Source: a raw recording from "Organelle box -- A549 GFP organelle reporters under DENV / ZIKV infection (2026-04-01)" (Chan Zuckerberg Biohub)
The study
Live A549 human lung adenocarcinoma cells, each well carrying one GFP-tagged organelle marker (SEC61B, TOMM20, EEA1 or CLTA), were imaged in 3D every 6 h on a spinning-disk confocal, either uninfected or infected with Dengue or Zika virus, two replicate wells per condition.

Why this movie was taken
It is one of 17 uninfected CLTA control fields (this one from well D2), a reference for the Dengue (18 fields) and Zika (17 fields) movies. It was not chosen for what it shows and may be uneventful. Left: GFP-tagged CLTA, a marker for clathrin-coated vesicles, as a maximum projection that may not span the whole cell depth; gamma 0.7, fixed contrast, brightest parts can saturate. Right: label-free phase, one plane, reconstructed from brightfield. No channel reports infection, and the predicted nucleus and membrane channels are not shown. Scale 0.352 µm per pixel. Only 4 frames, at 0, 6, 12 and 18 h after the first; filming began a few hours after virus was added to the infected wells. Cells can move, divide or detach unseen between frames. No correction for bleaching, drift or focus was added; fields of one well may overlap.

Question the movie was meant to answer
In uninfected cells, do the distribution and brightness of the CLTA signal, and the number, shape and arrangement of cells, change over 18 h, and if so how?

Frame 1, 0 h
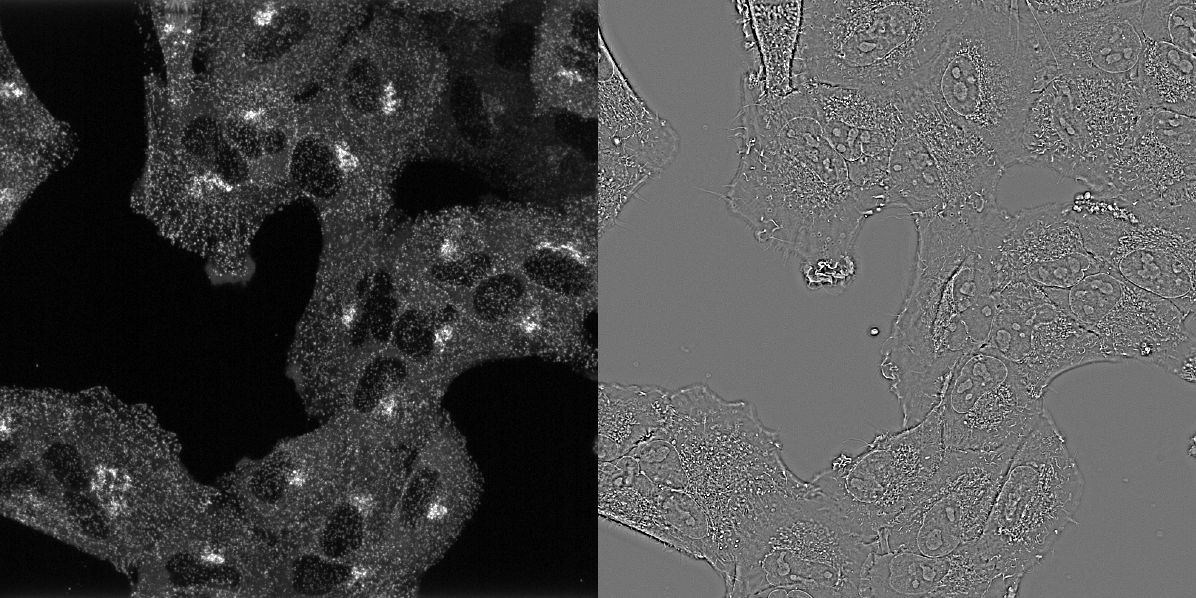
These uninfected A549 cells use clathrin to bud cargo vesicles from membranes, and GFP-CLTA, a light chain of the clathrin triskelion, reports where the coat assembles. From other work, AP2 recruits clathrin to plasma-membrane pits, which pinch off within about a minute, while AP1 and GGAs recruit it at the trans-Golgi network and endosomes. Dengue and Zika commonly enter by clathrin-mediated endocytosis, so this field sets the baseline for how clathrin and cell arrangement drift without virus. At 6 h intervals it can show redistribution, but not individual budding events.

The cells now look spread and healthy, joined in an epithelial sheet with open gaps. Each carries hundreds of fine CLTA puncta, probably mostly surface pits and vesicles; those seemingly over nuclei likely lie on membrane above or below, collapsed by projection. Most cells also concentrate CLTA in a bright patch beside the nucleus, probably trans-Golgi and nearby endosomes, and a haze between puncta fits unassembled cytosolic clathrin. A few cells toward the upper right are dimmer, suggesting uneven expression or depth. At one free edge, a cell extends a rough, phase-contrasted protrusion whose tip holds diffuse CLTA but few puncta, consistent with a ruffling lamellipodium. No cell is clearly in mitosis.

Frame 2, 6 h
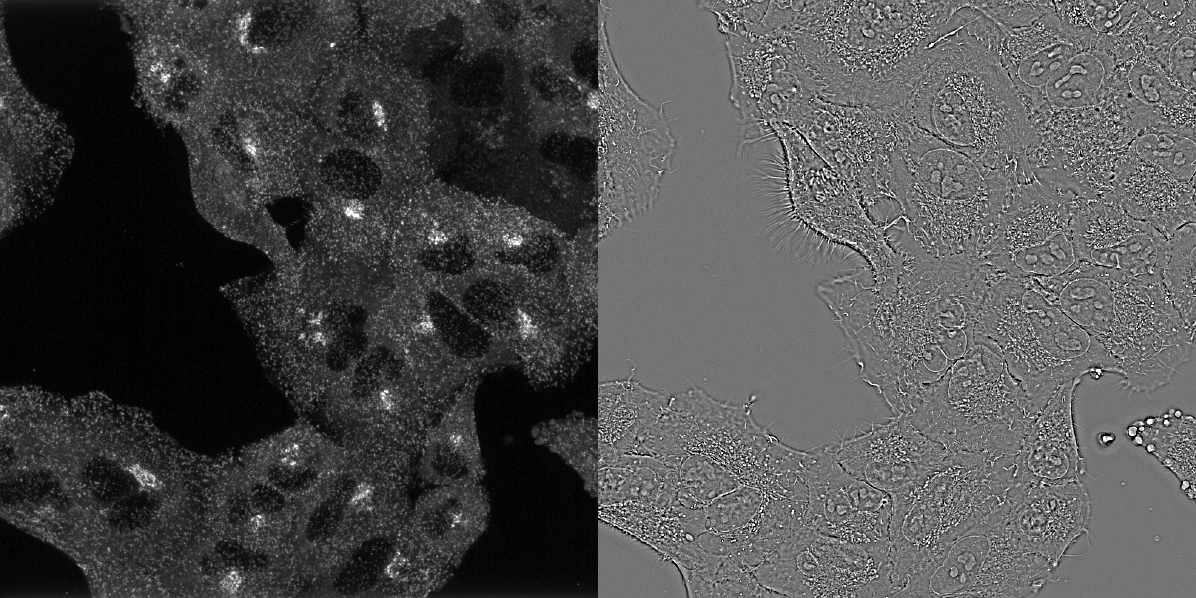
The sheet is remodelling its free edges and drawing together while its clathrin layout holds, and one edge cell is probably dividing. Cells have sealed the enclosed pocket of about 650 µm² between the upper and middle cells. Separately, the bay beside the ruffled protrusion has been pinched down to a small hole near the free edge, probably through actin-driven spreading and new contacts. The protrusion has gone, so it did not become a lasting advance there.

Nearby, a compact, high-contrast edge cell is fringed with fine spikes, probably retraction fibres. It shows no nucleus-sized void or compact Golgi-like patch; its CLTA haze is brighter and its bright puncta sparser than in neighbours, with two diffuse concentrations about 12 µm apart. That fits mitosis, when cells retract onto fibres (PMC9106588) and clathrin joins the spindle as well as coated pits (PMC7875487), but without a DNA or tubulin marker a thick, retracting interphase cell remains possible.

Elsewhere, cells keep dispersed puncta and juxtanuclear patches. In the lower left group, the broad patch beside two touching nuclei has become compact. The brightest structures are dimmer, though bleaching or focus could explain that. The upper-right cells remain dim beside bright neighbours, with a sharp border as at 0 h, favouring uneven expression. Two compact cells bordering the lower-right gap may be daughters of an unseen division, and another cell has moved into that gap from the edge of view.

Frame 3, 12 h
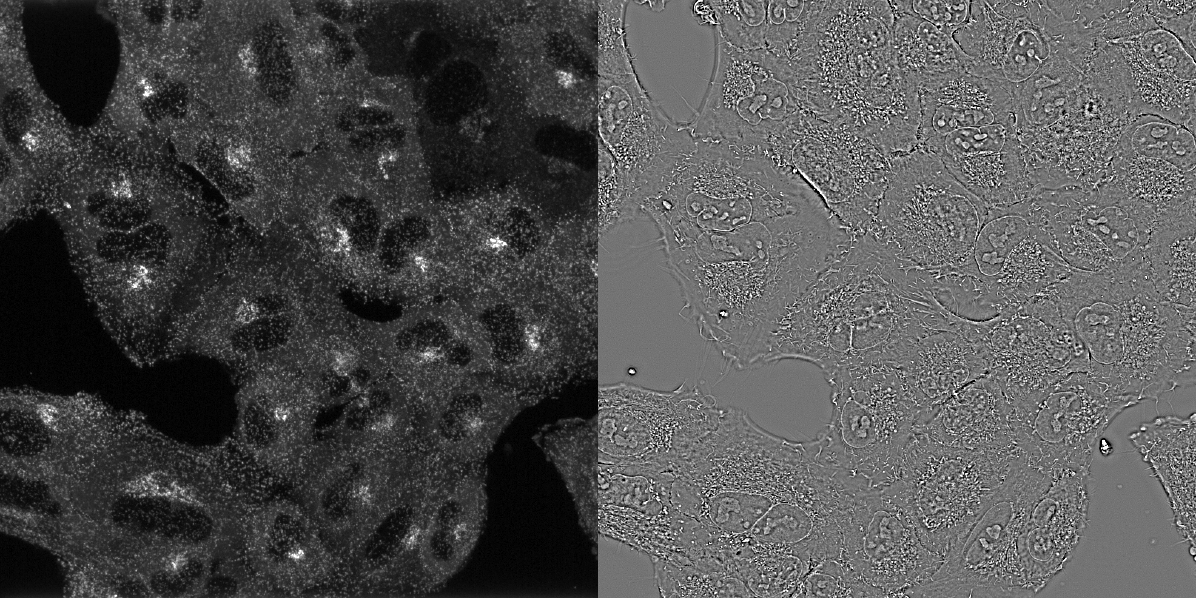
The epithelium has advanced into its largest gap, so cells from the left-hand group and the main sheet now meet and the open space is split into two smaller pockets, together less than half its area at 6 h. Spreading and migration by lamellipodia probably drive this, while the smooth concave rim of the lower pocket suggests contractile actin held between adhesions. One slit lies between the bridging cells and the main sheet, probably a contact not yet sealed. Two others lie within the sheet, where cells were continuous at 6 h, so joining is not one-way. The spiky fringe and its compact edge cell are gone, as expected if that cell divided or respread.

Within the bridge, two large, closely apposed nuclei have CLTA patches on opposite sides. They could be daughters, perhaps of that edge cell, but no border is resolved between them and a binucleate cell is at least as likely. A second, smaller pair with opposed patches lies in the upper sheet beside the dim cells, a more daughter-like arrangement.

Clathrin keeps its dispersed puncta and juxtanuclear concentrations despite this rearrangement. In the lower left group, the compact patch has become an arc about 24 µm long along the same paired nuclei, probably trans-Golgi reshaping locally. The dim upper-right cells remain dim, further supporting uneven expression.

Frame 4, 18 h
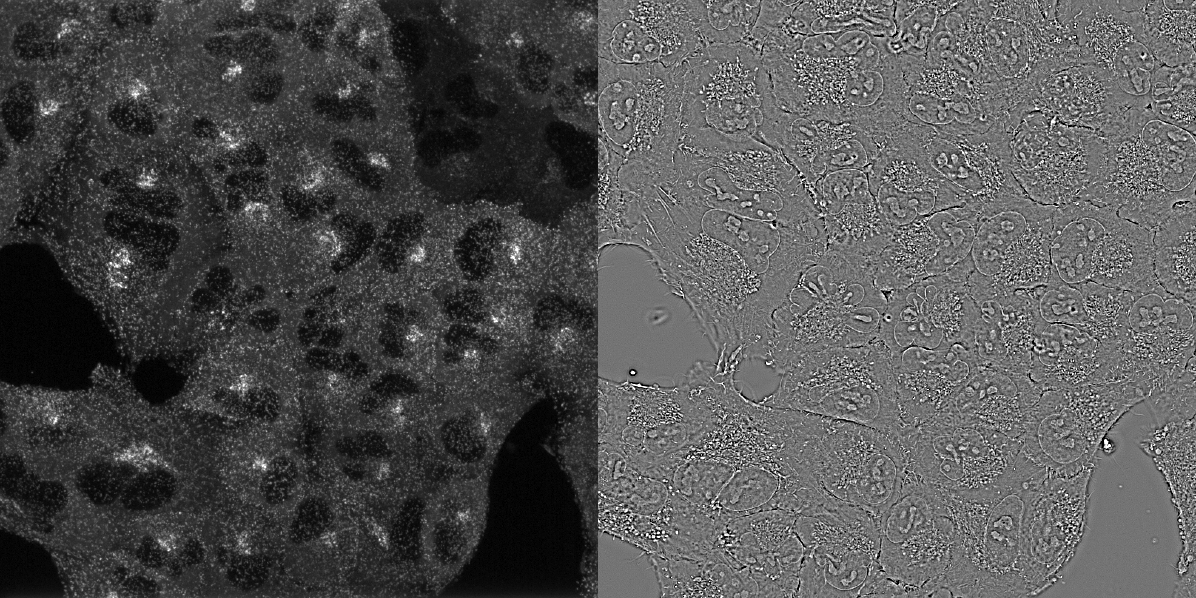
The sheet is closing its openings and packing more nuclei into the field while its clathrin layout stays the same. Cells have covered the upper-left gap and sealed the internal slits seen at 12 h, which favours temporary separations over lasting breaks. The lower pocket has been divided by a narrow cell bridge into a round hole about 16 µm across and a larger left-hand remnant; crawling and contractile actin probably both contribute. Cells now cover about 90% of the field, up from about 64% at 0 h, while a hand count of nuclei rises from roughly 27 to 48. Nuclei are often smaller too, so unseen divisions are likely, though migration into the field could add cells.

Near the centre, one cell has a strongly lobed nucleus with scattered CLTA spots instead of one compact patch. It is not alone: a neighbour has a flower-like nucleus and a weak patch, and a lobed nucleus beside a split patch was already visible at 6 h. Nuclear lobing is therefore a background feature of these cells; crowding, nuclear deformation or earlier faulty division could cause it.

Most other cells keep surface-like puncta and juxtanuclear patches at brightness similar to 12 h. The lower-left arc has shortened, suggesting that Golgi shape there keeps fluctuating, and the upper-right patch remains dim. The bridge pair with opposite CLTA patches remains together, so daughters versus binucleation is unresolved.

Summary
These uninfected A549 cells keep clathrin coats at the same sites while crawling, rearranging contacts and filling open ground. From other work, AP2-linked coats form at the plasma membrane, and AP1/GGA-linked coats at the trans-Golgi network and endosomes. GFP-CLTA fits both pools: dispersed puncta and a juxtanuclear patch in most cells.

At 0 h, broad gaps separate parts of the sheet, and one free edge bears a ruffled protrusion. By 6 h, an enclosed pocket between upper and middle cells has sealed and the protrusion is gone; a nearby compact edge cell with probable retraction fibres, hazy CLTA and no nuclear void is probably in mitosis. By 12 h, cells bridge the large left-hand gap; one slit remains along that seam and two have opened inside the sheet. By 18 h, the slits and upper-left gap are closed and the lower pocket is reduced to a small hole and a left-hand remnant. The lower-right gap persists but has roughly halved. Cells cover about 64, 70, 84 and 90% of the field in turn. Spreading, migration and division probably all contribute. The clathrin layout survives this remodelling.

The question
Partly answered. CLTA keeps the same overall distribution in all four frames: fine puncta plus juxtanuclear patches, with local changes such as the lower-left patch, broad at 0 h, compact at 6 h, a long arc at 12 h and shorter at 18 h. Typical cell brightness is stable, but the brightest puncta and patches dim by about a fifth over 18 h, mostly by 6 h. Three other uninfected fields show a similar fall, so it is a shared baseline; bleaching, focus and crowding cannot be separated. Cell arrangement clearly changes: gaps close, and an approximate hand count of nuclei rises from 27 to 48, faster than covered area, so cells become more crowded. Division is likely, but its share cannot be told from immigration. Six-hour spacing hides coat dynamics, and one field cannot represent all controls.

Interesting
1. Dim upper-right cells keep a sharp border with brighter neighbours from 0 to 18 h, with roughly a quarter to under half their signal, yet look ordinary in phase. They may be a low-expressing clone. I am fairly confident that expression differs, less so of clonality. Total clathrin immunostaining with GFP, plus lineage tracking, would test this.

2. Two kinds of paired nuclei occur. The lower-left pair shares one CLTA patch from 0 to 18 h, fitting a long-lived binucleate cell with one Golgi. Pairs with patches on opposite sides are seen at 12 h, one in the new bridge and a smaller one in the upper sheet; these could be daughters. Confidence is moderate for the first, low for the others. Membrane and Golgi stains, with imaging every few minutes, would separate these.

3. Lobed nuclei recur, one with a split CLTA patch at 6 h and others with scattered or weak CLTA near the centre at 18 h. Faulty division, nuclear deformation or crowding could disturb Golgi organisation; overlapping cells are possible. The nuclear shapes are clear, the link to CLTA weak. Lamin, TGN46 and centrosome staining across many such cells would test it. Such cells mean that scattered CLTA alone in an infected well need not be a viral effect.

